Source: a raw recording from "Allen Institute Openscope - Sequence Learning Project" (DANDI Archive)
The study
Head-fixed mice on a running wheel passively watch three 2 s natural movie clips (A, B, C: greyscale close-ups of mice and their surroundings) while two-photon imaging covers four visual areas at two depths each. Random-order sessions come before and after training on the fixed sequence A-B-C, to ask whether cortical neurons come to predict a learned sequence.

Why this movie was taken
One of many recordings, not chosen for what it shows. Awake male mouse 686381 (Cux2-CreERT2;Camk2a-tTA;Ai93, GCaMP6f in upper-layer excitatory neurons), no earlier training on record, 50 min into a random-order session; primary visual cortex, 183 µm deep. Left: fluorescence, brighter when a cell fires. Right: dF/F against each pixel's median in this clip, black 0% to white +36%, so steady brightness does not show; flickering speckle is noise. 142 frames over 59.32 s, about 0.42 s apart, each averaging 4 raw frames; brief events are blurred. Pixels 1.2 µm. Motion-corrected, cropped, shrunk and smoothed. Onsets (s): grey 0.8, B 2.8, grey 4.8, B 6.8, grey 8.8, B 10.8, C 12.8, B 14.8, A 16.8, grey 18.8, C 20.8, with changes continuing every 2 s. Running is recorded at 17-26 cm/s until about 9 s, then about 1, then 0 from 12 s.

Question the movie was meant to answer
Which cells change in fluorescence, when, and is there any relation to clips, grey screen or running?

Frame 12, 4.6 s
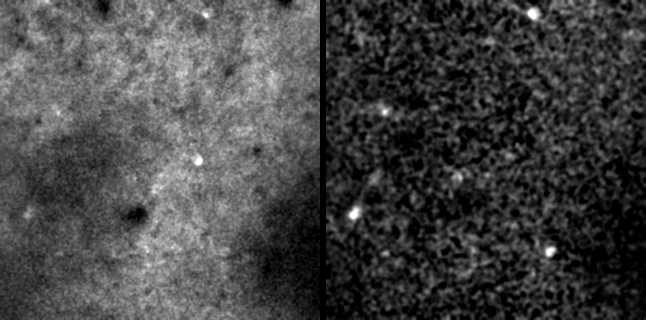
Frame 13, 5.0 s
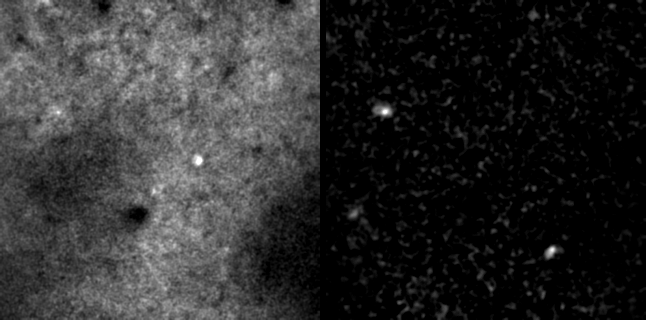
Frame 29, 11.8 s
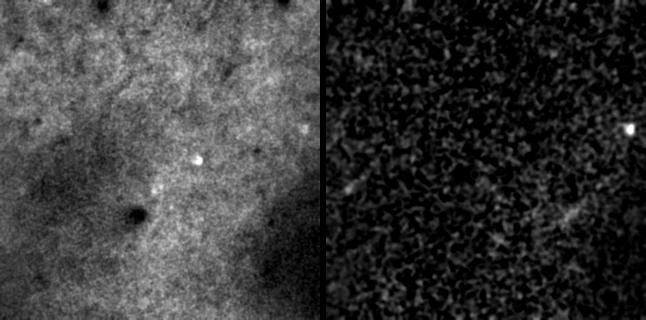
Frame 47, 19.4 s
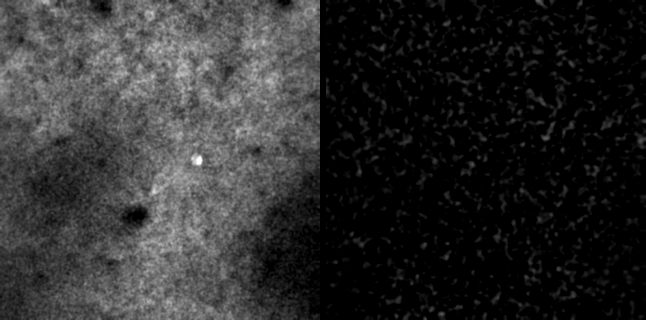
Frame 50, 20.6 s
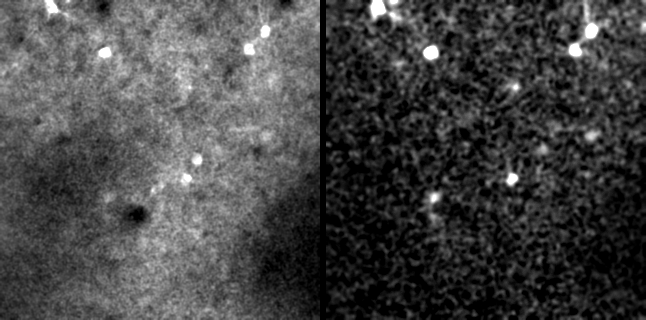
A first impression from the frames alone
Late-B and late-A responses come from places less than one soma apart: overlapping cells, two compartments, or one end-of-clip neuron. The notes treat these as two neurons. In the close-ups the late-B spot (4.6, 5.0, 16.8 s) and the late-A spot (18.5, 28.6, 48.4 s) have centres offset by what looks like less than a soma diameter, and the offset keeps the same direction each time. At 5.0 s the late-B spot has a bright compact core with a dimmer lobe on the side where the late-A spot sits. Inference: (a) two neurons overlap in depth with different clip preferences; (b) a small process of one cell lies over the soma of another; (c) one neuron fires at the end of both A and B, with different parts lit. Option (c) would make it tuned to time since onset or to the coming change, not to one image. It would also alter how many independent clip-locked cells are counted.

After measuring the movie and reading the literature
Two overlapping sources, not one end-of-clip neuron
Two flashes that look like nearly the same spot late in clips A and B come from two separate sources about 8 µm apart, each following only its own clip in this one-minute excerpt, so they do not show a single neuron that marks the end of any clip.

Two tests that would settle what these sources are, full-resolution frames and a depth stack, could not be run; nor could the whole session. What follows rests on eight events in one minute.

In mouse primary visual cortex two small spots flash late in clips B and A at almost the same place. Are they two overlapping cells, two compartments, or one neuron marking the end of a clip?

The observation holds. The B spot appears at 4 of 5 B presentations and the A spot at 4 of 4 A presentations, the last weakly. Their centres are 7.9 µm apart, in the same direction for all clear events; a repeating source elsewhere scatters by about 1.2 µm. Measured shifts are far too small to cause this. The dim lobe at 5.0 s points left and upper left, not onto the A spot.

The one-neuron reading fares badly. When each event is scored with footprints made from the other events, 7 of 8 go cleanly to their own source; the weak eighth goes to A with some B in it. Pooling A and B frames gives a second component 0.59 as large as the first, against 0.08-0.27 for single sources given the same test. The A source is silent at all 26 B, C and grey ends, and B peaks later than A. Clip locking survives a test with no chosen window. Some values go the other way: the B source reaches 2.9-4.1 sd at two C ends, 3.4 at one grey end and 2.4 at one A end. These are at or below its weakest B event (4.5) and I cannot fully explain them.

In the same field 19 days later, the B position is active at 3 of 5 ends of B and 0 of 24 others; the A position shows no response to A. This was looked up afterwards and at a depth 12 µm different.

Could processing have made it? Averaging four raw frames blurs timing and smoothing widens spots, but neither creates two repeatable positions. Overlap itself is a product of looking through a thick optical section. The one-minute excerpt limits the claim that each source follows only one clip.

Seen: two footprints with separate time courses. Untested: whether B is a soma partly out of plane or a process, and what drives either.

It is ordinary. Chance predicts about 3.6 such close pairs in this field, and six were found. Crosstalk between overlapping sources is a standard problem (PMC8815790), and sparse, well-timed movie responses are known in V1 (PMC8397750). No paper on this dataset was found. The practical point is to count two sources here, and to unmix them before interpreting either.

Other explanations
(b) A process of one cell over the soma of another: open, about 0.35. For: compact B core in some frames. Against: mean B footprint 9-11 µm wide. The deciding test (full-resolution frames or z-stack) could not be run.
(c) One neuron marking the end of any clip, different parts lit: about 0.02 in strict form. Against: two components, A source silent at 5 of 5 B, 8 of 8 C and 13 of 13 grey ends, later peak for B. For: frame 126 holds some of both, and B has minor values at A, C and grey ends. Two compartments of one cell that never fire together cannot be formally excluded by footprints alone.
(d) One source displaced by motion: about 0.01. Measured shifts are far under 6.6 px; frames 41 (B) and 45 (A), 1.7 s apart without running, already show both positions.
(e) Noise or display: under 0.01. I measured the fluorescence panel with its contrast undone, not the dF/F panel.
(f) Running: not the sole cause for B, which fired at 13.0 and 16.8 s with the mouse still. But B peaks run 0.49, 0.31, 0.34, 0.22, 0.07 over presentations, so running or adaptation may scale it; n=5 cannot tell.

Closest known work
Nearest: PMC8815790 (TUnCaT; opened, keyword passages). Same: neighbouring or overlapping neurons, axons and dendrites mix and give false transients, and the Allen SDK already regresses out crosstalk from overlapped pixels. Differs: a method, not this pair. What is left as new is only this one example.
PMC8397750 (opened, passages): same - mouse V1 excitatory cells answer natural movies in sparse, well-timed episodes (median 0.66 s) that keep their time but change in gain over weeks, which fits the B position 19 days later. Differs - overlapping pairs are not treated in the passages read.
PMC4974656 (opened, passages): nearby V1 cells are only weakly alike in tuning. Differs - gratings.
PMC10849505 (opened, passages): some V1 cells ramp towards the end of a grey gap even at baseline, relevant to (c). Differs - static image sequences.
PMC5661356 (ABLE), PMC5823956 (FISSA): search abstracts only; segmenting or decontaminating overlapping signals.

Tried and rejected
The scikit-image shift routine failed; my own correlation recovered an imposed 4 and 6 px shift.
My first label-shuffle p values used windows picked after seeing the events; replaced by the windowless test.
Density of close pairs, observed vs random: main 6 vs 3.56; others 36 vs 22.0, 0 vs 0.19, 4 vs 5.79, 16 vs 10.9, 2 vs 1.35. Three movies exceed chance by 1.5-1.7 fold. Some pairs share frames and may be one cell split in two, so I claim neither clustering nor strict chance.
Same field later: alignment correlation 0.735, 0.72 locally. B was looked up post hoc. The A position's best values there are at early B (top 0.5% and 1.7%), one C window (1.9%) and one grey window (2.8%) of 24 windows tried; I do not interpret them. Its silence may reflect depth, drift or a silent cell.
Not possible here: raw full-resolution frames, z-stack, whole session.

